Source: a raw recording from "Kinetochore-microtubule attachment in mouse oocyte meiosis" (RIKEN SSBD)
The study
The authors ask how the stability of kinetochore-microtubule attachments is regulated in mouse oocytes. They consider chromosome stretching, Aurora B/C kinases, the phosphatase PP2A-B56, BubR1 and Cdk1.

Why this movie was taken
It is one of several similar recordings of the outer and inner kinetochore, some labelled meiosis II and others the first 5 h of meiosis I, probably so that kinetochores can be followed and the stages compared; the record does not state its exact purpose. The folder and file name say meiosis II, though the archive title says meiosis I. The stage at the first frame is not recorded and no treatment is stated. "Nuf" in the file name is unexplained. Left: confocal fluorescence, a maximum projection of 30 planes 0.5 µm apart; green is Hec1-mEGFP (outer kinetochore), magenta is tdTomato-CENP-C (inner kinetochore), and overlap looks white. Right: transmitted light, middle plane only. Field 27 µm, 0.060 µm per pixel; 32 frames about 1 min apart, 0 to 30.91 min. Seven frames are missing and black. Projection hides depth, bleaching is uncorrected, contrast is fixed per channel, and whole-field jumps are probably microscope re-centring.

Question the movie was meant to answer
How are the kinetochores arranged, and how do their positions and the two markers' relative positions behave over about 30 min?

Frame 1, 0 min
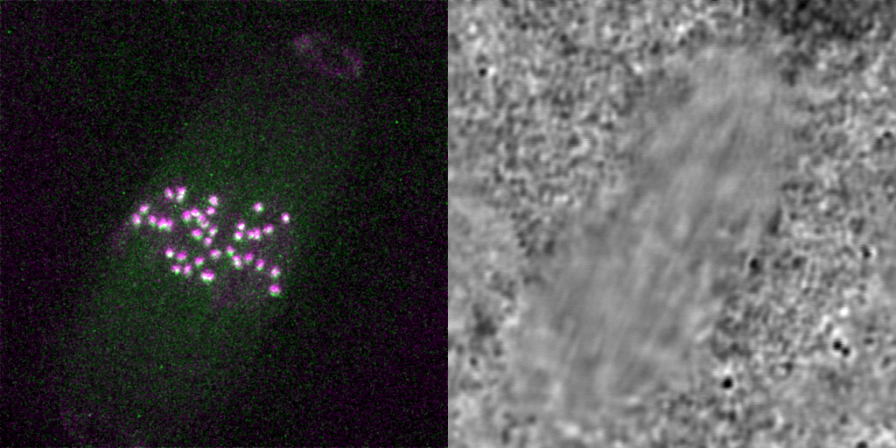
This is the meiotic spindle of a mouse oocyte, a bipolar microtubule array built without centrioles. At each kinetochore, CENP-C sits in the inner layer on centromeric chromatin, while Hec1, part of the Ndc80 complex, grips microtubules in the outer layer. In meiosis II, 20 chromosomes each carry two sister kinetochores that should attach to opposite poles, held under tension by centromeric cohesion until anaphase. The recording tests how steady those positions are, and whether the two layers stay in register as microtubules pull.

The spindle is already bipolar and the chromosomes are congressed. The spindle excludes organelles, leaving a smooth, streaked region about 25 µm long in granular cytoplasm, and Hec1 is also faintly diffuse through it. Dozens of kinetochores carrying both markers form a belt about 9 µm wide across mid-spindle, loosely in two bands a few micrometres apart, as expected for partners facing opposite poles. This looks like metaphase, though one frame cannot exclude late prometaphase. A count near 40 would not separate meiosis II from meiosis I, where fused sister kinetochores also give about 40 spots, and projection obscures pairing. Faint CENP-C signal outlines one broad pole, probably non-kinetochore protein. The layers largely overlap, so any offset is small at this scale.

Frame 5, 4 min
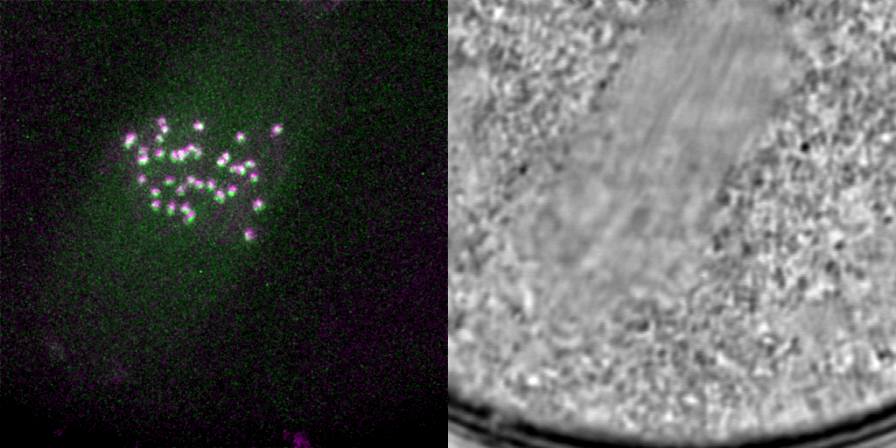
The spindle is holding its chromosomes at the midzone: the kinetochore belt stays about 9 µm across and no two sets part toward the poles, so anaphase has not begun. Within it, pulling stretches the belt at one flank. The outermost kinetochore there drifts toward the nearer pole while the flank kinetochore facing the far pole moves the opposite way, so the two go from about 4.4 to 6.6 µm apart. The outlier's gap to its nearest flank neighbour grows from about 1 to 2 µm, with a jump between 1 and 2 min to which that neighbour also contributes by moving toward the far pole. Microtubules shortening toward both poles probably pull these kinetochores apart, although spindle rotation could contribute in projection. The gap between the two bands looks clearer, perhaps for the same reason.

Hec1 and CENP-C remain together. Most kinetochores in both bands share one small offset direction, which points to channel misregistration rather than to opposite pulls. Faint CENP-C now marks the second pole too.

Spindle and oocyte surface shift together, so this is not spindle migration. One pole lies a few micrometres from the surface, with the axis steeply oblique; meiosis II spindles usually lie parallel, but one view cannot settle the stage.

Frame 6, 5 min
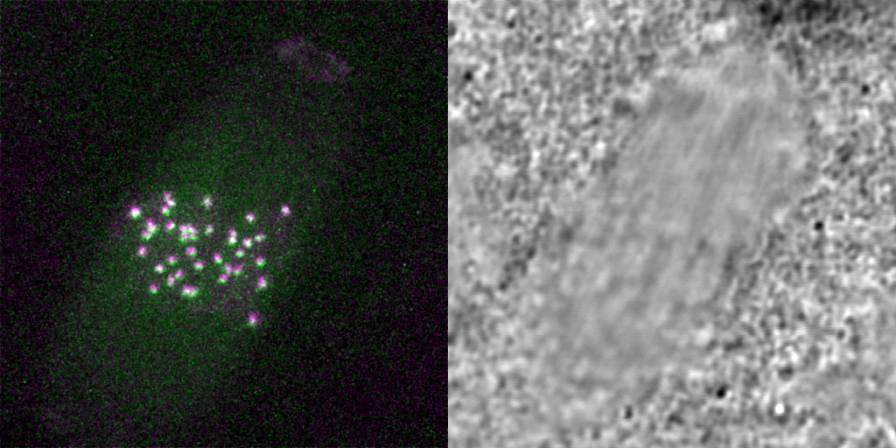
The spindle remains in metaphase: its kinetochore belt is still about 9 µm across and no two sets are separating. The whole oocyte has jumped nearly 5 µm in the field, and cytoplasmic granules move with it, so this is re-centring. It brings the far pole into view as a broad CENP-C-positive plate, about 13 µm from the belt and roughly equidistant with the near pole, supporting balanced pulling from both sides.

Within this steady belt, neighbouring kinetochores shift by up to about 0.5 µm, and the gap between the two bands is now less clear. Growth and shortening of attached microtubules probably drive this, though a few degrees of tilt or rotation could contribute. The outlying kinetochore stays about 2 µm from its neighbour, so its displacement has largely stalled.

Hec1 again lies on the same side of CENP-C in both bands. Oppositely pulled kinetochores should show opposite offsets, so channel misregistration dominates, and tension cannot be read from any single kinetochore.

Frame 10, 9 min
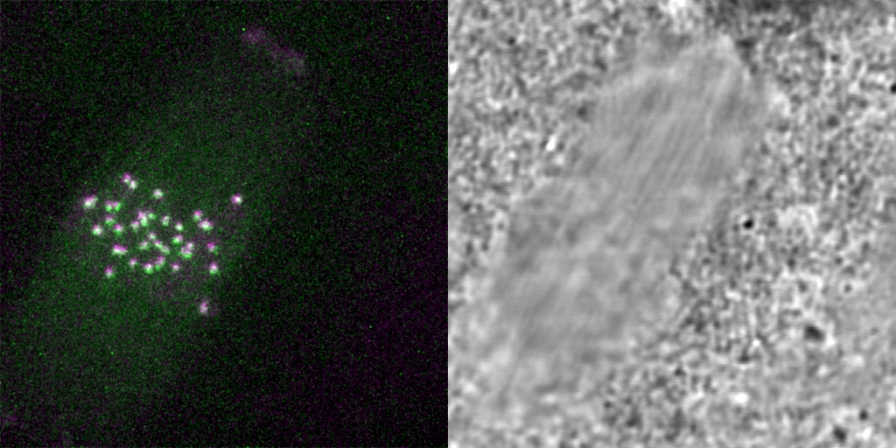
The spindle is still in metaphase, with cohesion evidently still holding partner chromosomes together. The kinetochore belt stays about 9 µm wide, and no two sets part toward the poles. At 6 min both CENP-C-marked poles are visible about 13 µm from the belt, so the spindle is not obviously elongating. The near pole also remains a few micrometres from the oocyte surface, and the shifts in the field again look like re-centring.

Within the belt, the gap between the two bands is clearest at 6 min, then narrows by 9 min as central kinetochores crowd together. Partner kinetochores may be moving closer as their microtubules grow and shorten. Slight rotation or tilt of the spindle could produce the same crowding in projection, and the missing frames hide individual paths.

The outlying kinetochore fluctuates between about 2.0 and 2.4 µm from its neighbour, neither rejoining the belt nor travelling on to the pole. Hec1 still tends to lie on the same side of CENP-C in both bands, which again points to misregistration rather than tension.

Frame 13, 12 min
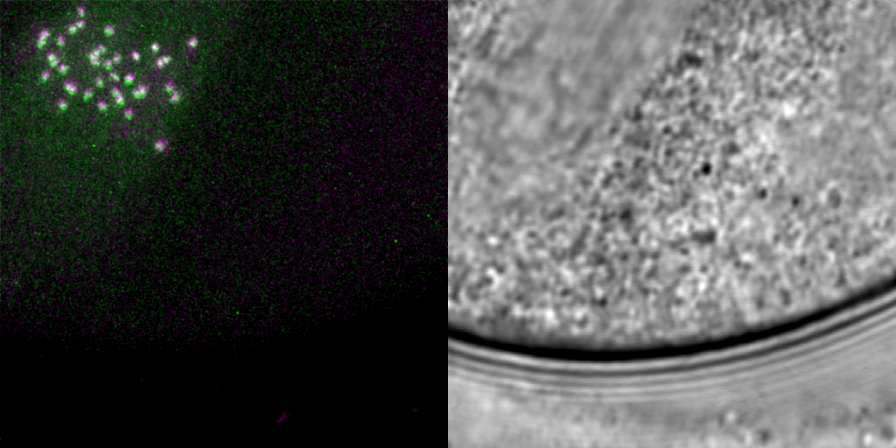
The spindle is still in metaphase: its kinetochore belt stays about 9 µm across, and the far CENP-C-marked pole is still about 13 µm from it at 11 min, so the spindle is not elongating. The large shift at 12 min moves kinetochores, granules and oocyte surface together, so it is re-centring, not spindle migration.

The flank beside the outlier is where attachments readjust. The gap between the outlier and its flank neighbour widens from about 2.5 to 3.1 µm between 9 and 11 min, but the neighbour makes the move, travelling up to about 0.9 µm closer to the flank kinetochore that faces the far pole. The outlier gains no distance from the far pole, staying about 16 µm away, so its own poleward excursion has stalled. The neighbour's microtubules have probably lengthened, or its partner's shortened, though depth changes could contribute. By 12 min another kinetochore protrudes from that edge of the belt, about 2.7 µm from the outlier. These look like local fluctuations, since the remaining kinetochores keep their overall arrangement.

Faint diffuse Hec1 also fills the cytoplasm and ends at the oocyte surface, consistent with a soluble pool. Most kinetochores still show Hec1 on the same side of CENP-C, as misregistration would produce.

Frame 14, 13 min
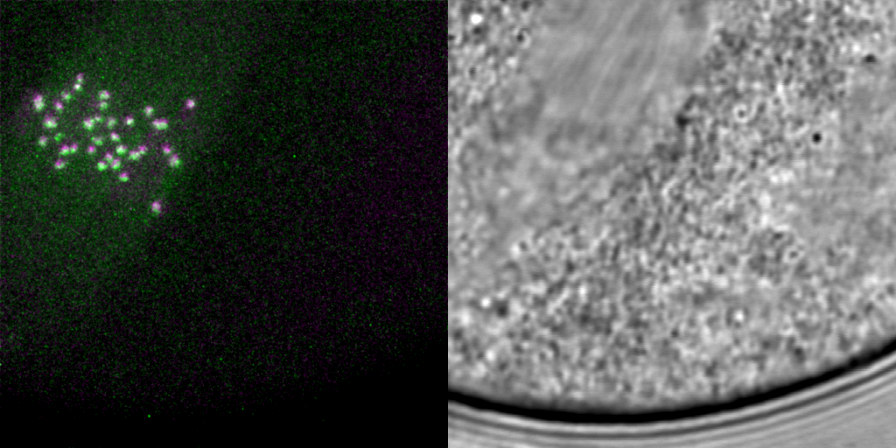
The spindle stays in metaphase, and its kinetochores largely keep their relative positions over this minute, so attachments are being held near balance rather than remodelled. The belt remains about 9 µm across with no poleward separation. Its shift of nearly 4 µm is matched by the oocyte surface, so this is re-centring again.

The outlying kinetochore holds still: it stays about 3 µm from its flank neighbour, and the second protruding kinetochore also remains at the belt edge, roughly 2.6 to 2.7 µm away. Both displacements therefore last beyond a single frame. Probably the outlier's microtubules are neither shortening nor growing much for now, with cohesion to a partner resisting further travel, but that partner cannot be identified in projection.

The organelle-free half-spindle now shows clear parallel streaks along the spindle axis, consistent with aligned microtubule bundles. These probably appear because the middle plane cuts the spindle better, not because the bundles have just formed.

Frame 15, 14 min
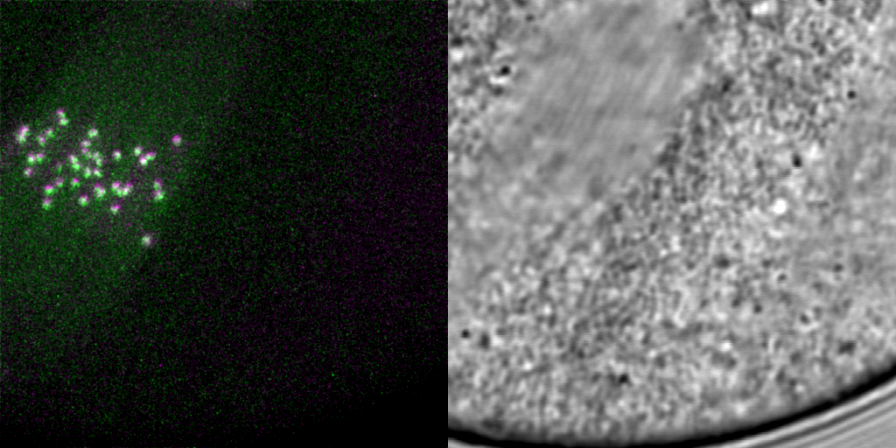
The spindle remains in metaphase, with attachments again holding near balance. The kinetochore belt is still just over 9 µm across, no two sets are separating, and individual kinetochores shift relative to one another by only a few tenths of a micrometre, much as before. Kinetochores, oocyte surface and recognisable cytoplasmic granules all move together by about 2 µm, so this is re-centring. It brings faint signal, probably the edge of the far CENP-C-marked pole, into view about 13 µm from mid-belt, giving no sign of elongation.

The outlying kinetochore is not moving away: its gap to the flank neighbour eases from about 2.9 to 2.8 µm, and it stays about 2.6 µm from the second protruding kinetochore. That argues against continuous poleward travel and fits a balance between its microtubules and a cohesion-linked partner. The easing is too small to call a return, because the neighbour's own movement or a change in depth could produce it.

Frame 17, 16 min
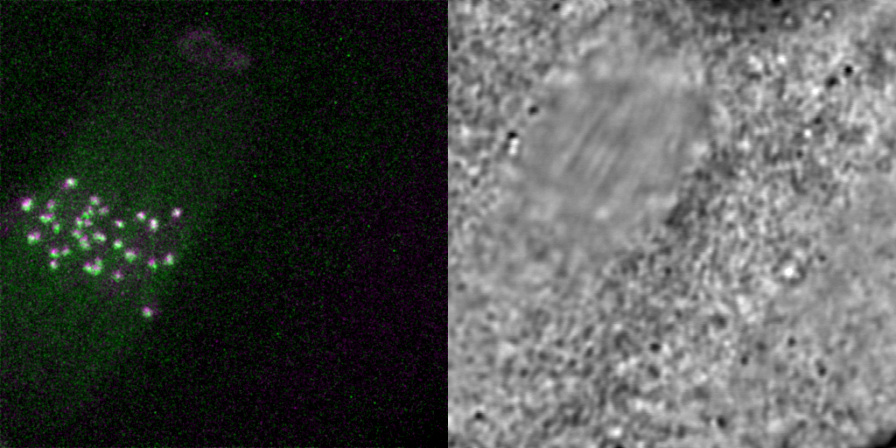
The spindle is still in metaphase, holding the whole belt in balance while kinetochores at its edges rearrange locally. The belt stays about 9 µm across, and the far CENP-C-marked pole, back in view, is still about 13 µm from it. That pole caps the end of the organelle-free zone, as a broad acentriolar pole should. The 4 µm shift is shared by the oocyte surface, so it is re-centring.

The two flank kinetochores nearest the outlier appear to swing around each other, parting from about 0.7 to 1 µm, mostly by 15 min. If their identities are followed correctly, the one that had lain nearer the far pole now lies nearer the near pole. At the opposite flank, one kinetochore moves roughly 0.5 µm toward the far pole. Microtubule growth and shortening probably drive both, though twisting of chromosomes or depth changes could mimic them.

The outlier itself holds station, 2.6 to 2.9 µm from its nearest neighbours, so its gap to any single neighbour is a poor measure of poleward travel. Hec1 offsets on single kinetochores remain uninformative.

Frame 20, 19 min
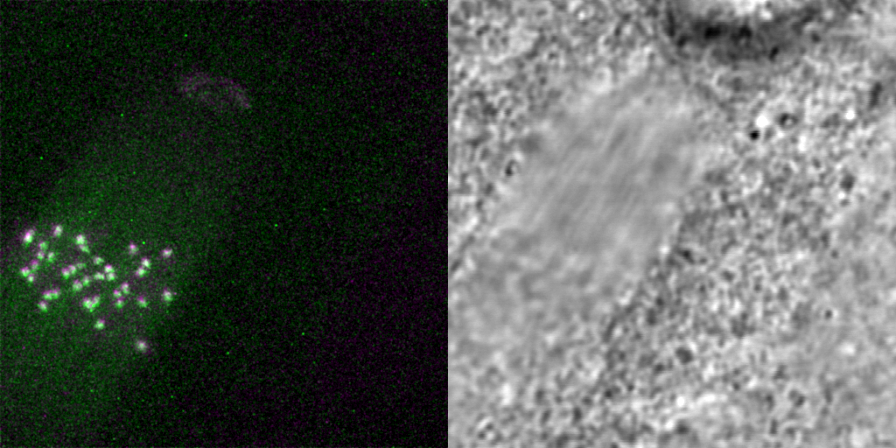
The spindle is still in metaphase, holding partner kinetochores together while single attachments readjust at both faces of the belt. The belt stays about 9 µm across with the far CENP-C-marked pole still about 13 µm away, and no two sets separate. The common 2 µm shift is probably re-centring.

The second protruding kinetochore moves about 0.9 µm toward the near pole relative to its cluster, mostly between 18 and 19 min. On the far-pole face, another appears to fall back toward the belt by roughly 0.7 µm. At the flank, the two kinetochores beside the outlier part from about 1 to 1.7 µm by 18 min, mainly along the spindle axis. Kinetochore microtubules probably shorten for some and lengthen for others. The two bands as a whole do not slide past each other, so spindle rotation explains little of this, although depth changes could still contribute.

The outlier barely moves relative to the belt, consistent with balanced forces rather than steady poleward travel. The two markers remain together.

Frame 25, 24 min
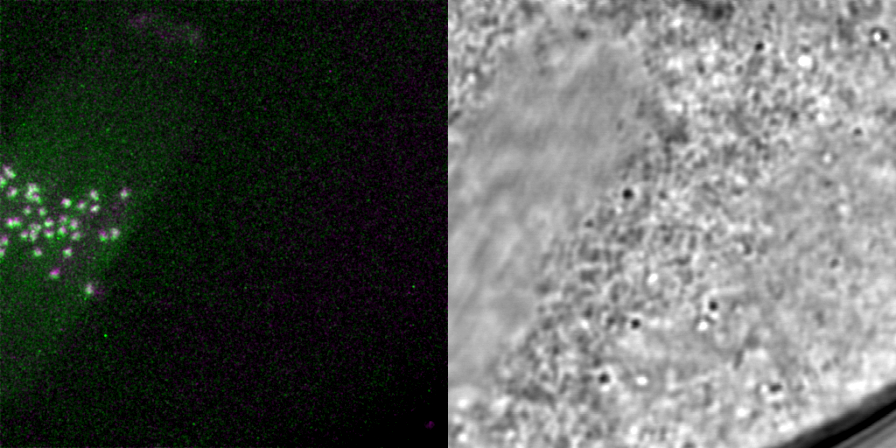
The spindle is still in metaphase, with kinetochores rearranging locally while the spindle keeps its length. The far CENP-C-marked pole stays about 10 µm from the same flank kinetochore, and no two sets part toward the poles. The belt is now partly outside the field, so its full width cannot be checked. Pole, belt and cytoplasmic structures share the large shift between 22 and 24 min, which also brings the oocyte surface into view. That fits re-centring.

At the flank beside the outlier, two kinetochores close from about 1.5 to 0.8 µm, mostly by 21 min, then stay close. Unequal microtubule growth and shortening, or a chromosome turning, probably brings them together, though a change in depth could contribute.

The outlier swings in and then out. It eases toward the flank kinetochore facing the far pole, from about 5.8 to 5.4 µm, by 22 min, then moves poleward again by roughly 0.8 µm, while those two neighbours move toward the far pole. Its gap to them opens from about 2.5 to at least 3.3 µm. The second protruding kinetochore stays beside it, now about 2.3 µm away, so both are displaced on the near-pole side. This looks like microtubules of opposite sides alternately shortening and growing. The Hec1 to CENP-C balance on the protruding kinetochore goes up and down between frames, so a weak Hec1 reading at 24 min is not evidence of loss.

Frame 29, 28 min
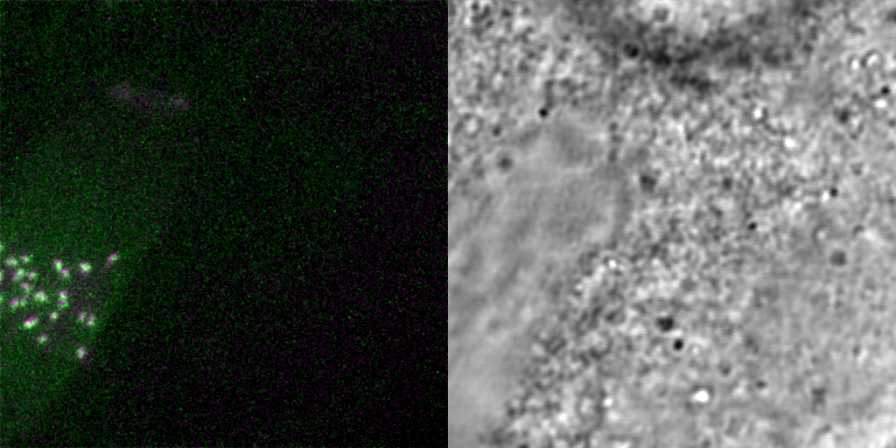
The spindle remains in metaphase, with attachments on one flank readjusting while its length holds. The far CENP-C-marked pole stays about 10 µm from the flank kinetochore facing it, and no two sets part toward the poles, although only part of the belt is now visible. The 4 µm shift is shared by pole, belt and cytoplasm, so it is re-centring.

The two flank kinetochores beside the outlier move roughly 1 µm toward the near pole, with much of the shift already evident by 26 min. The outlier shows little net movement relative to the far pole, so its gap to them closes from about 3.3 to 2.1 µm. The neighbours have approached it, rather than it returning to the belt. Their microtubules probably shortened together, though chromosome turning or depth changes could contribute; whole-spindle rotation alone would not readily move these two and spare the outlier.

The protruding kinetochore stays displaced but now shows clearer Hec1, which weakens the possibility of lasting Hec1 loss.

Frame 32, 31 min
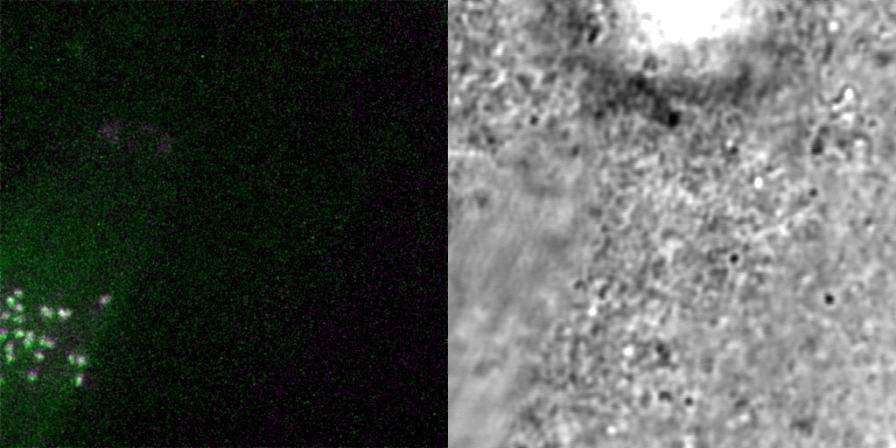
The spindle ends the recording still in metaphase, and the outlying kinetochore is now being drawn back toward the belt. Between 29 and 31 min it moves about 0.9 µm closer to the far CENP-C-marked pole and about 1.3 µm closer to the flank kinetochore facing that pole. Of the two kinetochores beside it, one shows little net movement and the other moves the same way but less far, so the gap shrinks from about 1.9 to 2.2 µm at 28 min to 1.2 to 1.4 µm. Its microtubules probably lengthened while its partner's shortened, with cohesion linking the two, although a change in depth or chromosome turning could contribute. This partial return argues against permanent detachment from the belt.

On the far-pole face, the edge kinetochore and its neighbour separate sideways from about 1.8 to 2.6 µm, a local rearrangement rather than anaphase.

The pole stays about 10 µm from the edge kinetochore, giving no sign of elongation. Over 31 min, local mobility coexists with a stable metaphase arrangement, but sister tension and meiotic stage remain unresolved.

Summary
The mouse oocyte's acentriolar spindle holds its chromosomes at mid-spindle by pulling them toward two broad poles, presumably while cohesion resists separation. It looks metaphase-like at 0 min, and no two sets of kinetochores part by 31 min. The kinetochore belt stays about 9 µm across while it is fully in view. When visible, the far pole stays about 13 µm from mid-belt and about 9 to 10.5 µm from the flank kinetochore facing it, so the spindle shows no elongation.

Individual kinetochores are more mobile. One at the flank moves outward toward the near pole, its distance from the far pole growing from about 14.4 to 16.1 µm by 5 min. It then fluctuates around 16 µm until 29 min and falls back to about 15 µm by 31 min. Changes in its gap to its neighbours in between, wider at 9 to 11 min and narrower at 24 to 28 min, come mostly from the neighbours moving. Another kinetochore protrudes from the belt by 12 min and moves further poleward by 19 min. Microtubule growth and shortening probably drive these movements, though depth changes could contribute.

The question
The movie partly answers it. The kinetochores lie in a mid-spindle belt, loosely in two bands facing opposite poles. This arrangement persists through 19 min, and the part still in view at 31 min fits it, while single kinetochores shift by tenths of a micrometre to over 1 µm. Field jumps are re-centring.

Hec1 and CENP-C stay together throughout. Hec1 intensity at kinetochores is nearly constant, whereas CENP-C falls to about half. Diffuse CENP-C in the spindle falls too, so bleaching of tdTomato is more likely than loss from kinetochores. Most of the offset between the markers, about 0.07 µm, points the same way in both bands, as channel misregistration would. Once this shared part is removed, Hec1 lies on average about 0.02 µm farther toward the pole than CENP-C in both bands. Another oocyte labelled meiosis II shows a similar shift. That fits Hec1 being the microtubule-facing layer, but the average does not measure tension and single kinetochores cannot be read. Projection, missing frames and the belt leaving the field prevent reliable pairing or tracking, and the meiotic stage remains unresolved.

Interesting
1. The outlier stalls and partly returns. It may lie on a chromosome whose opposing pulls rebalance slowly. I am confident of the excursion, less of its cause. Three-dimensional tracking with labelled microtubules and chromatin would test it, as would altering Aurora B/C activity.

2. The outlier and the flank kinetochore facing the far pole lie about 4.4 µm apart at 0 min, 6.9 µm at 5 to 10 min, 5.4 µm at 22 min, 6.1 µm at 24 min and 5.0 µm at 31 min. If they are partners, one chromosome stretched and relaxed. From 2 to 26 min the outlier has no other resolved kinetochore within about 2 µm, whereas sister centromeres at mouse metaphase II were reported 1.6 ± 0.2 µm apart [PMC6680117]. That favours a meiosis I bivalent or an unusually stretched chromosome, unless two sisters overlap in the one spot. Pairing is a guess. Chromatin labelling and a chromosome spread from the same oocyte would test it.

3. CENP-C signal also appears away from kinetochores. A faint haze fills the belt, where diffuse Hec1 shows no matching sharp rise. It is probably the chromatin, because the same marker outlines whole chromosomes in an oocyte of this dataset from meiosis I. Broad plates or arcs mark the poles, and a weaker signal in the Hec1 channel follows the same outline, so tdTomato-CENP-C is not the only source there. It may be shared non-kinetochore protein, crosstalk or autofluorescence. Similar pole signal recurs in two other oocytes labelled meiosis II, but its origin is uncertain. Unlabelled oocytes, free tdTomato and endogenous CENP-C staining with a pole marker would distinguish these.

